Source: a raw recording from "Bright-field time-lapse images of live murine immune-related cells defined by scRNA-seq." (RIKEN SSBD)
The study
The depositors filmed single live mouse cells without labels, then isolated each with an automated cell picker and assigned its type by single-cell RNA sequencing. One set covers three cell lines (T cell, leukemia, hematopoietic progenitor), the other primary blood mononuclear cells.

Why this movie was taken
It is one of many single-cell recordings in a collection pairing label-free images with sequencing-defined types; it was not chosen for a particular event. The cell was assigned to the leukemia line; the lines were apparently imaged as a mixture (inferred from the file name). No treatment, stimulus or control is recorded; medium, temperature and substrate are unknown. Greyscale bright field, Nikon Ti2-E, 20x objective, one focal plane: brightness is optical contrast and depends on focus, not a reporter. 30 frames, 1 min apart, 0 to 29 min. The field is a 32 x 32 µm crop, enlarged 4x to 400 x 400 pixels (0.08 µm per pixel), with fixed contrast and no frames dropped or averaged. The crop appears to be re-centred on the cell in each frame (inferred), so travel across the dish cannot be read. Any other cell in view is of unknown type.

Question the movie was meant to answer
What do the shape, outline and internal texture of this cell look like over 29 min, and do they change?

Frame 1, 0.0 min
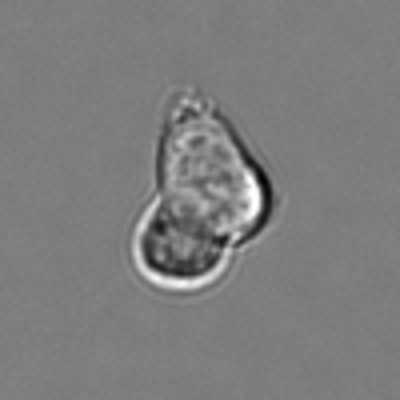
The system is a live mouse leukemia cell, a blood-lineage cell that normally grows loose or weakly attached. Its outline is set by the actomyosin cortex under the membrane: even tension keeps such cells round, whereas local weakening, contraction or actin assembly produces bulges, a constriction or a drawn-out tail. The nucleus typically fills much of the interior, with organelles packed around it. With no treatment recorded, the movie probes only spontaneous shape and texture over 29 min, for a cell whose type sequencing assigned.

At the start the object is far from round. A tapered body about 12 µm long narrows to a ruffled, granular tip, and a smooth, rounded lobe about 7–8 µm wide joins its broad end at a notch on each side. The lobe and body have opposite edge contrast, so they probably lie at different heights or differ in thickness. One polarized cell could explain this, with the tip a uropod-like tail and the lobe a forward bulge; two touching or overlapping cells, or a late division, could too. No continuous boundary clearly separates the two parts, and the mottled texture does not identify a nucleus. The smooth, intact outlines give no clear sign of fragmentation. Direction of movement cannot be judged from one frame.

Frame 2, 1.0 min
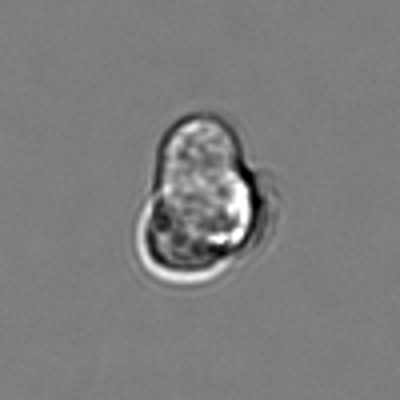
Over this minute the cell pulls in its drawn-out end and rounds it off. The ruffled, granular tip is gone, replaced by a smooth dome about 7 µm wide, and the whole object shortens from roughly 16 to 14 µm. A living cortex can remodel this fast: actin in the ruffles probably disassembled while myosin tension drew the tip in. A bleb that swelled there and then filled with cytoplasm is an alternative, since the dome already holds mottled texture. Such quick loss makes a stable uropod less likely than the first note suggested, though a tail can retract.

The broad flank has also changed, its outline now uneven and more strongly contrasted, with a faint fringe outside it that could be a thin sheet of membrane or an out-of-focus bulge. The rounded lobe persists but projects less, and the notch on the flank side is shallower. One reshaping cell fits this, but two overlapping cells remain possible. No cleavage progresses.

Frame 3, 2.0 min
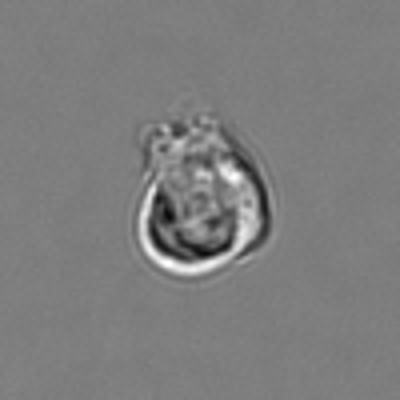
The cell draws its body together and turns the smooth dome back into a ruffled end. The long dome, about 7 µm wide, is replaced by a short, uneven end with knobs roughly 1 µm across, while the rest broadens to nearly 11 µm. Contents of the dome have probably moved into the body as cortical tension pulled it in, leaving excess membrane thrown into folds or small blebs. A change in height or tilt could contribute.

The ruffles return at the pole that carried them at 0 min, so the earlier doubt about a uropod-like pole should be softened: its shape is unstable, but its position may persist.

The rounded lobe now runs almost smoothly into the body, and both notches have largely filled in, which argues against advancing cleavage. The flank fringe is gone, leaving a smooth bulge. The lobe's edge still seems to run inside this bulge, so overlapping cells remain possible. A dark inner curve could be a nuclear edge, but focus could produce it too.

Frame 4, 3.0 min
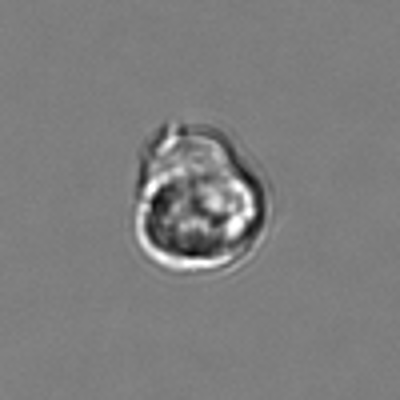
The cell smooths its ruffled pole into a dome again while drawing the rest into a compact, rounder body. The knobs give way to a low dome about 7 µm wide, leaving one short fold or spike on its shoulder, and total length falls from about 13 to under 12 µm.

This pole has now been ruffled, smooth, ruffled and smooth, which fits repeated blebbing: pressure swells weakly supported membrane into a dome, then actin and myosin rebuild beneath it and pull it in, wrinkling the surface. In other cells a cycle takes about one to two minutes, so one frame per minute could miss phases. Actin-driven ruffling remains possible.

The flank bulge now shares the body's rounded contour, and the lobe edge once seen inside it is broken into patches, weakening the overlapping-cell reading there. However, a partial rim now separates dome from body, so a second cell is not excluded. The inner curve suggested as a nuclear edge has not persisted; contents or focus have shifted.

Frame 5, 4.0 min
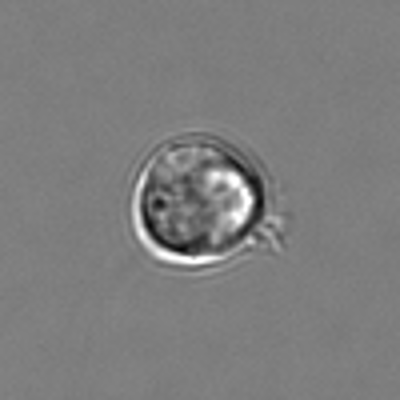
The cell rounds up, probably because cortical tension has become more even and drawn the dome into the body. The dome, its partial rim and the shoulder spike are gone, leaving one smooth contour about 10 µm across. That single outline strongly favours one reshaping cell over two overlapping cells or a late division, though a hidden cell directly above or below cannot be strictly excluded.

The cell also now bears a tuft of fine projections, reaching about 2–3 µm from its flank, roughly opposite the former spike. These could be retraction fibres, or membrane folds or filopodia holding surplus membrane as the body rounds; attached debris is less likely but possible. Their new site weakens my 2-min suggestion of a persistent ruffled pole, unless the cell rolled between frames and carried the folds round.

The contents look rearranged, with a compact dark spot about 1 µm wide that could be a vesicle, a granule or a focus effect.

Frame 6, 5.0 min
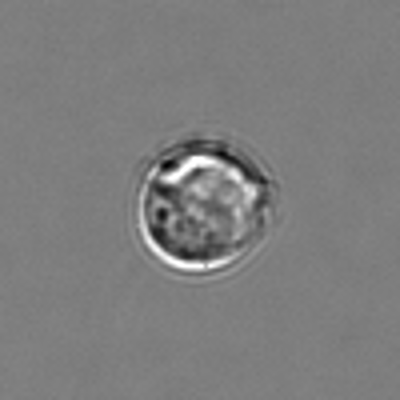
The cell stays round but takes in, folds down or moves out of focus its tuft of fine projections, so rounding has not stopped its surface remodelling. No free strands remain, only an uneven rim and a small corner nearby. Actin disassembly and cortical tension could resorb such projections within a minute. Overall width stays near 10.5 µm, so the cell is no longer compacting measurably.

Along one side, a sharp scalloped inner edge now sets off a peripheral crescent about 1–2 µm deep, with a dark oval pocket at one end. A broad, shallow bleb lifting membrane from the cortex could produce this; so could a folded-back ruffle or a membrane sheet at another height. The edge need not be nuclear.

The compact dark spot keeps almost the same place near the opposite rim from the former tuft, supporting a vesicle or granule over a passing focus effect. Its position also argues against much in-plane rolling during this minute.

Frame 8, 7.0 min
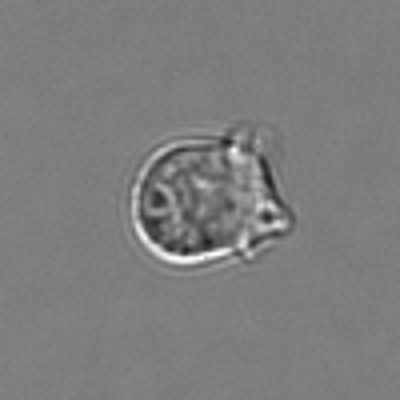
The cell breaks its round symmetry again, keeping most of its cortex smooth while one side ruffles and then pushes out. By 6 min the peripheral crescent is gone, which fits a short-lived bleb or fold, and a fringe of fine folds reaching about 2 µm returns on the side that bore the tuft. By 7 min that side carries a blunt, tapering protrusion, small knobs flank its base, and the cell has lengthened from about 10.5 to nearly 13 µm. Local actin assembly probably drives this, perhaps drawing on membrane stored in the folds; a pressure-driven bulge later reinforced by actin is an alternative.

Ruffling on the same side since 4 min partly restores the idea of a persistent active pole, which I had weakened. Whether it is a leading edge or a uropod cannot be told without travel.

The dark spot near the opposite rim persists, now ringed, favouring a vesicle or vacuole. A second spot sits in the protrusion and could be a vesicle or a gap between folds.

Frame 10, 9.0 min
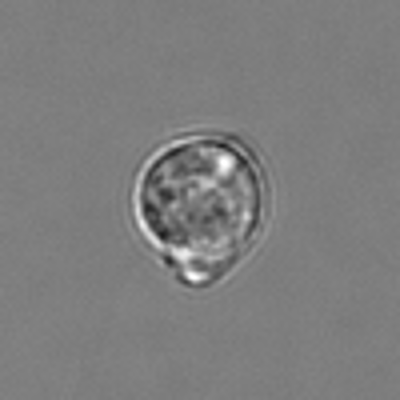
The cell resolves its broad ruffled side into one narrow projection, then draws that in as a blunt cap. By 8 min the flanking folds are gone and the body is round again, about 10 µm across, with a thin tail reaching roughly 3 µm. By 9 min the tail is shorter and wider. Cortical tension probably pulled the body round and gathered surplus membrane into the tail, which then partly retracted; pressure-driven filling could also have widened it.

The projection lies about 60° around the cell by 8 min and slightly farther by 9 min, whereas a dark spot stays near its earlier position. If that is the same vesicle, the active zone shifted along the cortex, or a new projection replaced the old, rather than the whole cell turning in-plane; out-of-plane tilt remains possible. My persistent pole is therefore better described as a mobile active zone. The spot has lost its ring, and a new bright spot near the far rim could be a vesicle or a fold.

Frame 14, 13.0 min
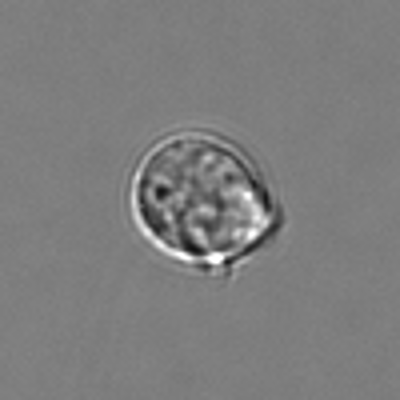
The cell runs another round of surface remodelling, and its active zone swings back toward the flank that bore the tuft. By 10 min the blunt cap has given way to a frayed fringe about 7 µm wide. By 11 min this has gathered into a knobbed cluster, and by 12 min it has smoothed into a tapered corner. By 13 min the corner is sharper, with a nearly straight edge running to a small new knot of folds. Actin-rich ruffles probably formed, then contraction pulled them together. The straight edge suggests taut membrane or a thin sheet rather than a pressure-inflated, rounded bleb, so my 3-min blebbing account does not cover this phase well.

The dark spot holds its place near the far rim and is ringed again, supporting a vesicle or vacuole and arguing against in-plane rolling. The active zone therefore seems to wander about 60–70° within the half of the cortex facing away from it, while the opposite cortex stays smooth. The bright spot is gone by 10 min and was probably a transient fold or focus effect.

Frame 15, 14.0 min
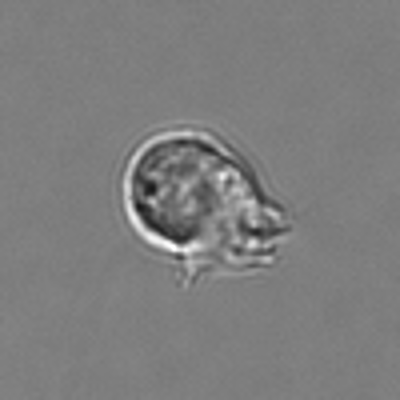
The cell polarizes again: its active zone pushes out into a ruffled front or tail while the opposite cortex stays smooth and rounded. The sharp corner and straight edge at 13 min open into several finger-like folds about 1–3 µm long, and the cell lengthens from about 12 to 13.5 µm. The small neighbouring knot becomes a branched tuft nearly 3 µm long, and a faint margin spans from it toward the fingers. Actin assembly in a thin, folded sheet probably drives this, with the tuft as filopodia or retraction fibres; a taut sheet buckling as tension drops could look similar.

The smooth rim fades beside the tuft, where a pale, granular zone joins the body to the fingers, suggesting thinner cytoplasm there. The darker rounded part might hold the nucleus, but no nuclear edge is clear.

The dark spot stays near the far rim, arguing against in-plane rolling. This lobe-plus-ruffled-end shape recalls 0 min, supporting one repeatedly polarizing cell.

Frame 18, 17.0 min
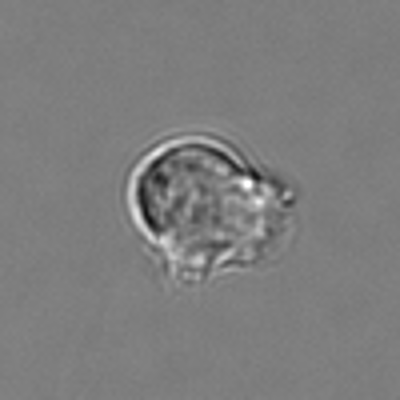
The cell fills its thin ruffled side with cytoplasm, then ruffles again over an even wider stretch of cortex. At 15 min the fingers and tuft of 14 min have become a pale, granular sheet with a straight edge, running between stubby fingers and a small lobe about 3 µm wide. By 16 min this region is a smooth, rounded bulge with mottled contents, and the fingers have collapsed into a knobbed cluster at its shoulder. Cortical tension probably drove cytoplasm into the sheet while contraction gathered the folds; a change in height could contribute.

By 17 min the bulge's rim has broken into folds, with a new flap near the former tuft and a faint margin beside the remaining knob. Actin assembly probably restarted there. Activity now spans about 130° at once, so my single wandering zone of 60–70° was too narrow.

The dark spot stays under the smooth far cortex, though fainter and some 15–20° farther round than at 15 min. The darker rounded part has merged with the rest, weakening my nucleus suggestion.

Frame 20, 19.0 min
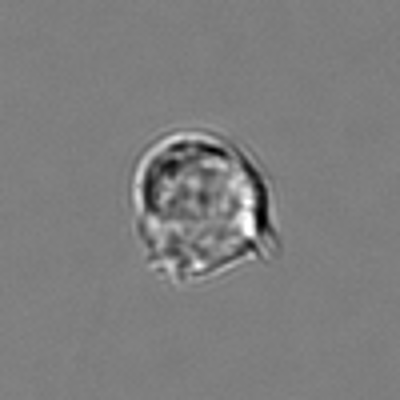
The cell pulls most of its wide ruffled side back into a round body, then opens two active sites again. By 18 min the knob, folds and faint margin of 17 min are gone, length falls from about 13 to 11 µm, and surplus membrane is gathered into one frayed tuft about 2 µm long near the site of the 17-min flap. Cortical contraction with actin disassembly probably did this within a minute, so the 130° span I described was a brief phase, not a lasting state.

By 19 min the tuft persists as ragged folds, and a corner with two fine spikes has appeared roughly 80° away. A nearly straight edge about 5 µm long joins them, as at 13 and 15 min. Membrane pulled taut between two held points would explain this recurring shape; those points may be attached to the substrate, but a stiff actin sheet could look the same.

The dark spot still lies under the smooth far cortex, but since 15 min it has moved about 40° around the cell. If it is the same vesicle, either the cell is turning slowly in-plane or the vesicle is travelling beneath the cortex.

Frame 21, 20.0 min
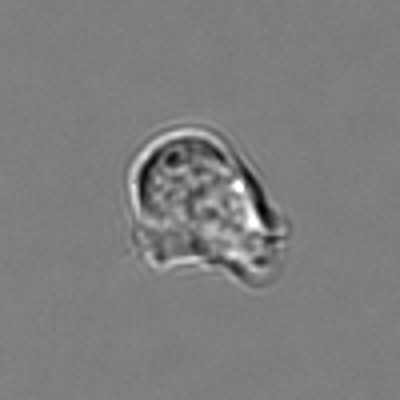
The cell now favours one of its two active sites, pushing the spiked corner out into a blunt lobe while calming the other. Over this minute the corner becomes a lobe about 4–5 µm wide, and the cell lengthens along that axis from about 12.5 to 14.5 µm. Mottled contents and a dark pocket reach into the lobe, but its outer margin is faint. This suggests that cytoplasm is entering a thin, probably actin-supported sheet, though pressure-driven swelling is possible. A short fold remains on its shoulder, probably a remnant of the spikes.

The ragged tuft has smoothed into a small corner, and the straight edge between the sites is now concave. Tension between two held points would bow an edge inward like this, which modestly supports my 19-min reading over a stiff sheet; outgrowth of the lobe alone could also leave a hollow.

The dark spot is sharper and partly ringed but keeps its place near the smooth far cortex, so the reshaping stays largely on the active side.

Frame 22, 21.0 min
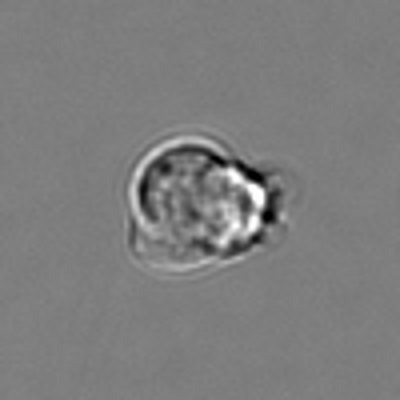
The cell reverses the lobe it favoured at 20 min, pulling it back into a rounder body while the quieter site swells. The lobe shortens into a knobbed, steep-sided margin with a faint fringe about 2 µm beyond it, and the cell shortens from about 14.5 to 13 µm. Contraction with actin disassembly probably drew the lobe in and piled up its membrane. The very strong contrast there suggests thick, crowded folds, though a change in height could add to it.

The concave edge is now convex, bounding a smooth, pale bulge beside the former tuft. Cytoplasm displaced from the lobe may have filled it as edge tension fell, much as at 16 min. The body's rim still runs partly inside this bulge, so a bleb lifting off the cortex is also plausible. The 20-min preference for one site was therefore brief, not a lasting polarity.

The dark spot has lost its ring but stays near the smooth far cortex, giving no sign of in-plane rolling.

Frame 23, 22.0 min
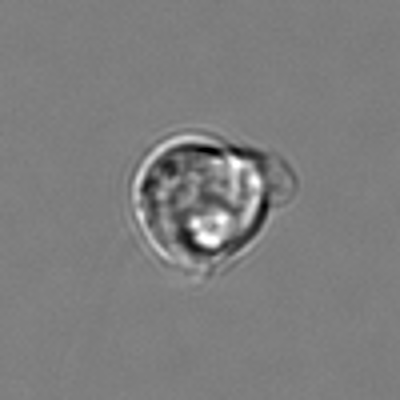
The cell pulls both swollen regions back into a nearly round body about 11 µm across, leaving two small sites of surface activity. The knobbed margin of 21 min becomes a mostly smooth rim, and the pale bulge shrinks to a frayed tuft about 1 µm long. Cortical contraction probably drew them in, gathering surplus membrane into the tuft.

Where the faint fringe lay, the cell now carries a smooth, rounded projection about 4 µm wide and 2.5 µm long. Its clear contents, with the body's rim partly visible at its base, fit a bleb of membrane lifted off the cortex by pressure; a thin actin sheet could look similar. Blebbing therefore remains plausible beside the ruffling and taut edges seen earlier.

A strongly contrasted cluster about 3.5 µm wide appears just inside the tuft. It could be collapsed folds above or below the body, or vesicles taken in with folding membrane; focus may exaggerate it. The dark spot keeps its place, again giving no sign of in-plane rolling.

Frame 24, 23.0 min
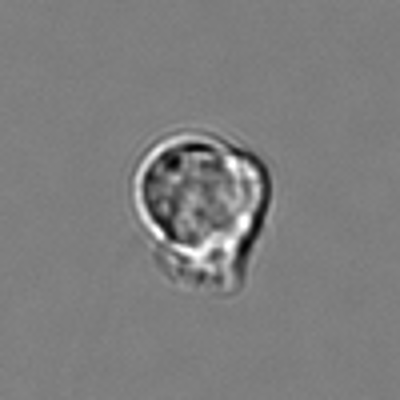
The cell switches its activity between sites again, drawing in the rounded projection and spreading a ruffled skirt from the site of the tuft. The clear projection is gone and a smooth rim closes over its place. Loss within a minute fits a bleb whose cortex was rebuilt and contracted, though a thin sheet could also have folded back.

The frayed tuft has become a pale, pitted protrusion about 7 µm wide and 3 µm long, stretching the cell from about 11 to 13 µm. One side is drawn into a nearly straight flank, and the body's rim still marks the protrusion's base. Actin assembly in thin, folded membrane probably drives this; pressure from the retracting bleb may have helped.

The strongly contrasted cluster vanishes just as this skirt appears beside it, so it was more probably gathered folds that opened outward than the internalised vesicles I suggested, though focus could contribute. The dark spot, now sharper, keeps its place near the smooth far cortex.

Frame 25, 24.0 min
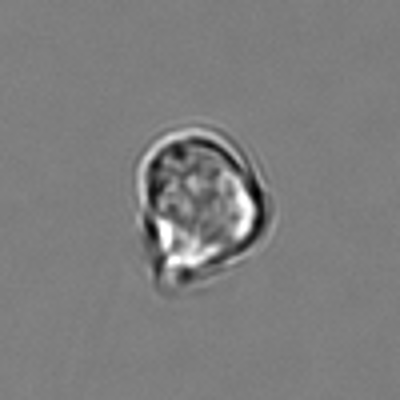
The cell gathers its broad ruffled skirt into a single tapered corner, probably as actin disassembles and cortical contraction draws the thin membrane together. The skirt, about 7 µm wide a minute ago, narrows to a tip about 3 µm wide with one dark pocket. Overall length stays near 13 µm, so this is consolidation rather than full rounding.

The tip lies near the skirt's opposite end from the straight flank of 23 min. That flank has relaxed into a rounded shoulder, while a nearly straight edge about 5 µm long now runs from this shoulder to the tip. Taut membrane again fits, but any held point at the old flank has let go, so such attachments would be short-lived. The body rim that marked the skirt's base is broken up and mottled contents reach toward the tip, suggesting that cytoplasm refilled part of it; a height change could contribute.

The dark spot, now smaller, stays near the smooth far cortex, again giving no sign of marked in-plane rolling.

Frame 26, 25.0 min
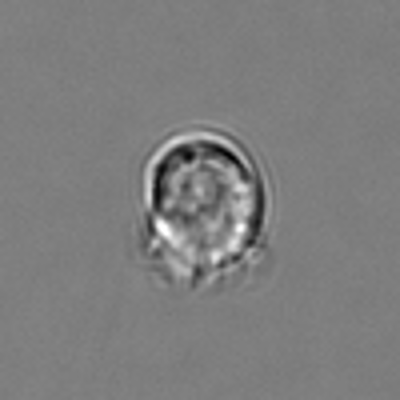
The cell rounds its body again while its single tapered corner gives way to a wide fringe of fine folds. The main body becomes a nearly round profile about 10–11 µm across, and the fringe, reaching about 2 µm, now covers roughly 90–100° of the cortex. It includes a small tuft on one flank, a short central spike and a tiny loop on the other flank. Cortical tension probably drew the cytoplasm inward, leaving surplus membrane in folds; fresh actin assembly could have raised ruffles as well.

The straight edge of 24 min has become a beaded, frayed rim, as a taut membrane would if it went slack and buckled. The wide fringe returning within a minute shows that the 24-min consolidation was brief.

A pale inner arc now lies 1–2 µm beneath the smooth cortex. It could be part of a nuclear edge, but earlier arcs did not last and focus could produce it. The dark spot remains under that cortex but has crept about 30° around the cell since 22 min, in the same sense as between 15 and 19 min, so slow turning or a travelling vesicle remains possible.

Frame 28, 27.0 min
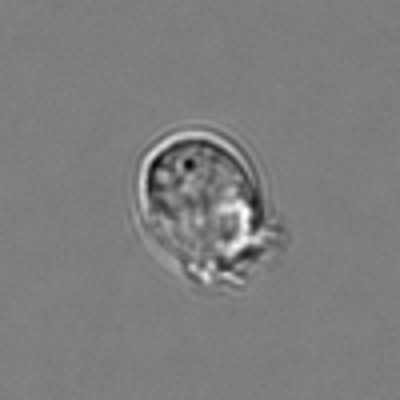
The cell inflates its frayed side into one broad, smooth bulge, then draws part of this in as a compact ruffled corner. By 26 min the fringe is gone and a bulge about 10 µm wide replaces it, with a notch on one flank and a small beaded tuft on the other. The body's rim continues briefly inside the bulge near the tuft, which fits pressure lifting membrane off the cortex and unfolding stored membrane. Cytoplasm filling an actin-supported sheet, or tilt, could look similar.

By 27 min the tuft has smoothed away, while knobs and finger-like folds about 1–2 µm long appear toward the notched flank. Actin assembly and contraction probably rebuilt the bulge unevenly, collapsing it there. A strongly contrasted hook just inside may be crowded folds, as at 22 min.

The dark spot, faint at 26 min, returns sharp and round slightly deeper from the smooth cortex, supporting a vesicle or granule. The inner arc of 25 min has not persisted, weakening its nuclear-edge reading.

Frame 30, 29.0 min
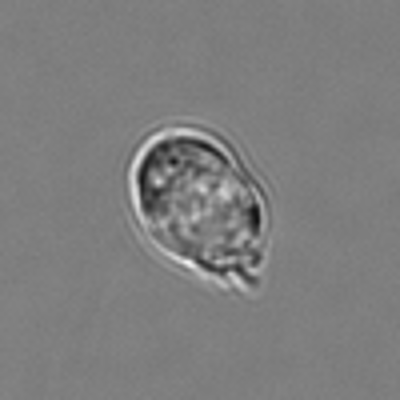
The cell gathers its ruffled corner into one narrow tip, then swells beside it and shifts the tip around the cortex. By 28 min, the scattered folds have drawn into a two-fingered tip about 2 µm long, with nearly straight flanks leading to it and a second, blunt corner. By 29 min, one flank has become a rounded shoulder, the blunt corner has smoothed out, and the folds lie about 30° farther round. The cell is now about 15 µm long. Contraction probably gathered the folds, then cytoplasm filled the slackening flank; blebbing could also have raised it. The strongly contrasted hook vanishes with the scattered folds, which fits crowded folds, though focus may contribute.

The shallow notch between shoulder and smooth lobe recalls 0 min, supporting that shape as one polarized cell, but its axis has turned: smooth cortex now covers the direction in which the ruffled tip pointed then. The dark spot stays near this smooth cortex. Over 29 min the cell therefore remodels repeatedly, mostly away from a smooth region that itself reorients, with no visible division or fragmentation. Whether the active side is a front or uropod stays unresolved, as does the nucleus.

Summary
At any moment the leukemia cell keeps much of its cortex smooth while another part pushes out and retracts. Actin assembly probably raises folds and thin sheets, pressure sometimes swells them, and myosin contraction pulls them in, gathering surplus membrane in tufts; no molecule was labelled. A tapered, two-part shape at 0 min rounded to about 10 µm by 4–5 min, favouring one cell, and activity moved to nearly the opposite side. A protrusion formed by 7 min, became a narrow tail at 8 min, then ruffled, tapered and fanned out by 14–17 min. The cell rounded again at 18 min, lengthened to about 14.5 µm at 20 min and rounded at 22 min with a clear, bleb-like projection. Ruffled skirts, corners and one broad bulge alternated until a ruffled tip formed at 29 min.

The polarity axis is not fixed. The smooth region swung roughly 100° around the cell over the movie. The dark spot held nearly still until 15 min, then moved unevenly with two reversals: about 90° from its 5-min position at 26 min, and about 70° at 29 min.

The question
The cell alternates between a nearly round body and an elongated, polarized one, with folds, fine projections, taut edges and bulges changing within a minute. Its interior stays mottled, with one recurring dark spot and transient strongly contrasted patches. The movie clearly shows that shape and outline change: compare 0, 5, 17, 22 and 29 min. It answers the texture part only partly, because focus and height alter contrast and no nucleus is identifiable. No division or fragmentation is visible. Front and rear stay unknown without travel.

Three other recordings of the leukemia line show comparable behaviour: rounding, elongation, and frayed or ruffled ends often opposite a smooth lobe or cap. It is therefore not peculiar to this cell. It is not clearly specific to the line either: a progenitor-line cell was lobed and ruffled for its first 5 min before rounding, whereas a T-line cell stayed nearly round with small surface bulges. A handful of cells cannot show how common each pattern is.

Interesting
1. The smooth region and dark spot turn in the same overall sense (5, 17, 26, 29 min), but the smooth region turns farther. Rigid rotation of the whole cell alone therefore fits poorly; a polarity axis that reorients relative to the contents, perhaps with some turning or tilt, fits better. I am moderately sure of the drift, less of the spot's identity, and height affects how the rim looks. Surface beads with membrane, lysosome and nuclear dyes in 3D would separate these.

2. Clear bulging and ruffling occur on the same cell (22, 23 min), suggesting a switch between pressure-driven blebs and actin-driven protrusion. In primary T cells, partial loss of Arp2/3 activity weakens the cortex and triggers blebbing [PMC7028084], so a local fall in branched actin is one possible trigger. I am moderately sure of two forms, unsure of mechanism. Image F-actin and membrane every few seconds, with and without myosin or Arp2/3 inhibition.

3. Nearly straight edges form between corners (13, 19, 24 min), and one turned concave at 20 min. Brief substrate attachments could hold membrane taut. I have low confidence in adhesion, since stiff sheets could look similar. Interference reflection imaging on adhesive and non-adhesive surfaces would test this.

